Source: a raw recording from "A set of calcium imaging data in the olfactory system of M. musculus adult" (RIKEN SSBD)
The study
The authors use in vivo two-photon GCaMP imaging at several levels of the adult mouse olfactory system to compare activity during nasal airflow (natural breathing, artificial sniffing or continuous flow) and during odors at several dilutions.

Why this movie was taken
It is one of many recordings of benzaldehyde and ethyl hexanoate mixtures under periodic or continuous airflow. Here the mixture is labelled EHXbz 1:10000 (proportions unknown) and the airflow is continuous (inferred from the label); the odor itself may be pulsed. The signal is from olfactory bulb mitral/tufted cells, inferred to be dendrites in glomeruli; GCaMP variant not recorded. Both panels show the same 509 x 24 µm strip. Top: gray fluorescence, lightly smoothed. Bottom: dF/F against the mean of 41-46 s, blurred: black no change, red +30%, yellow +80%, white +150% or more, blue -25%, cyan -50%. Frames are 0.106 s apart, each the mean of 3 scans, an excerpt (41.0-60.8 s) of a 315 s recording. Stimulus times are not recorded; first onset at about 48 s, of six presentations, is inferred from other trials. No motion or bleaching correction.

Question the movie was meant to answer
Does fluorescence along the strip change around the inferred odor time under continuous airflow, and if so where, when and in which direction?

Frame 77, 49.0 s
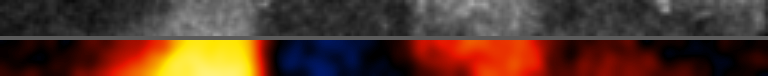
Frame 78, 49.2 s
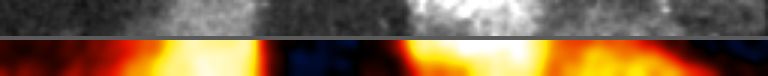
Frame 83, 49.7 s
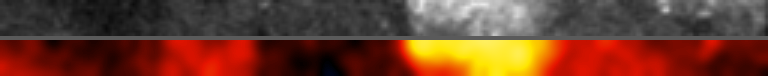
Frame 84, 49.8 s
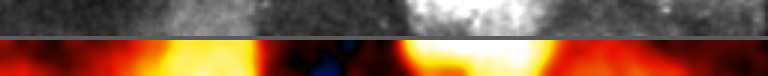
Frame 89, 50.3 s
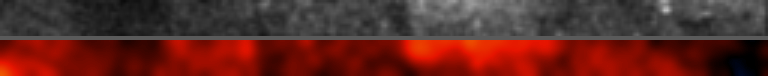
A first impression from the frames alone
Two equally strong odor-sized volleys about 0.7 s apart under inferred continuous airflow. Frames: the same domains jump at 49.0 s, fall steeply, then jump again at 49.7-49.8 s to about the same height. Established: continuous nasal flow removes the respiration-locked bulb rhythm in rats (PMC3027679), so a single sustained response might be expected. Inference: a full-strength second volley argues against strong receptor adaptation and points to uneven odor delivery, residual breathing that gates odor access, or a bulbar rhythm that the odor starts. The two strongly driven domains show no comparable rhythm before the odor, so any gating would have to become visible only with odor.

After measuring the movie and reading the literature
Odor under steady airflow evokes paired response bursts
In 2 of 2 recordings labelled continuous nasal airflow, a smell evoked two similar-sized bursts about 0.6-0.7 s apart in a mouse olfactory bulb, but no odor, airflow or breathing trace exists, so the cause is untested and may simply be how the odor was delivered.

What cannot be tested comes first. There is no odor, flow or breathing trace, only the first of six presentations is available, and the probable source paper was not accessible. The cause of the pair is therefore untested.

What is seen is solid. In 2 of 2 continuous-airflow recordings the odor evokes two volleys. Exactly two peaks occur in 20 of 32 strip bins in each movie and in 0 of 192 non-odor windows in each; the remaining bins have one peak, none or, in one case, more. In file 23 domains A, C and D peak near 49.2-49.3 s and again near 49.9 s, with second peaks 0.92-1.08 of the first. In file 21 the ratios are 0.87-1.00. 'About 0.7 s' suits A; C is nearer 0.6 s. A and D are unclipped, so their near-equality is not a display effect.

The excerpt, averaging and scaling are unlikely to have made it. Three-scan averaging blurs over 0.1 s, and a simulated common pair of 0.65 s is recovered within 0.02 s. No frames repeat. Weakly driven areas do not darken at the dip. One landmark match failed at frames 78-79 of file 21 while two others held. The 20 s excerpt does hide whether later presentations repeat the pair.

Shifted by 0.14 s the two trials superimpose in A, C and D (r 0.94-0.997), so volley 2 follows volley 1 rather than the recording clock. Before odor, A has no 1.664 Hz component above noise, while periodic sniffs give about half of baseline. Common-mode rhythm is not above shuffle (p=0.81, 0.13), though p=0.13 leaves room for weak residual breathing.

The leading reading, that odor arrived in two episodes (about 45%, inferred), rests on odor-locking and on intervals close to those under 0.6 s sniffs. Several measurements go against it: intervals differ between domains beyond sampling error, A and C swap order, similarity to the periodic traces is strong only in D, and C has small late bumps in both trials. A bulb rhythm started by odor (25%) or breathing-gated access (22%) remain live. The inference of weak receptor adaptation does not follow unless odor was steady.

Nearest opened work is PMC9145232, where mouse bulb output follows delivered odor fluctuations; PMC3027679 tested continuous clean air only. What might be new is the odor-locked, domain-specific interval in one strip and two trials, and only if delivery was steady. The claim extends no further than these recordings.

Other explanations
1. Bulbar rhythm or inhibition-and-rebound started by one odor step, about 25%. For: odor-locked in 2 of 2; domain-specific intervals; small third bump in C. Against: near-full second volley in several domains, then nothing in A and D; period close to the rig's; no interneuron or receptor-axon data.
2. Residual breathing or nasal-flow modulation gating odor access, about 22%. For: shared across domains; C's late bumps; weak 1.36 Hz common-mode activity before odor in file 21 (p=0.13), and B reaches the edge of its null at 1.664 Hz (0.062 against a 95% level of 0.061). Against: A's 1.664 Hz amplitude is 0.007-0.008, versus about 0.5 under sniffs; common-mode power not above shuffle in either continuous movie (p=0.81, 0.13) but clear in periodic file 22. A free-running gate should vary volley 1 and the interval; n=2 is weak. Gating of odor alone, invisible in air, is not excluded.
3. Onset plus offset response, about 7%. Odor duration is unknown, so not excluded.
4. Motion, splice, display scaling, about 1%: argued against by checks.

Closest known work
Nearest: PMC9145232 (opened, passages): mouse mitral/tufted cells encode odor fluctuations to at least 20 Hz. Same: bulb output follows delivered pulses, which would make the two-puff account ordinary. Differs: natural breathing, electrophysiology. Left as possibly new: an odor-locked pair under nominally continuous flow with domain-specific intervals (2 of 2 trials), only if odor and flow were steady.
PMC3027679 (opened, passages): in rats continuous clean airflow never induced a slow LFP rhythm. Same: no rhythm before odor. Differs: that test used deodorized air, so it does not predict one sustained odor response.
PMC6597857 (opened, passages): GCaMP transients in mitral/tufted cells after single artificial inhalations. Differs: 150 ms inhalations every 4 s.
PMC13330860 (opened, passages): a sniff aligns human bulb theta (2-8 Hz) that times odor responses; like rival 1. Differs: human LFP, faster rhythm.
PMC7378796 (opened, passages): respiration-locked GCaMP signals in mouse bulb.
Iwata et al. 2017: not opened.

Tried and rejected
Phase-correlation shift gave 5-10 px jumps; rejected because the crop included C's active edge, replaced by landmark tracking. My earlier statement that the punctum stayed within 1 display pixel was wrong for file 21. My earlier comparison with periodic movies quoted only D; all domains are now given. Single-domain 1.2-1.6 Hz pre-odor peaks are not common across domains by shuffle. Direct pacing by the sniff clock is not favoured (0.14 s shift). Sampling bias as the cause of the A-C interval difference was simulated and rejected. Spontaneous B and E event intervals are irregular, 0.6-7.6 s. One last literature search was refused.

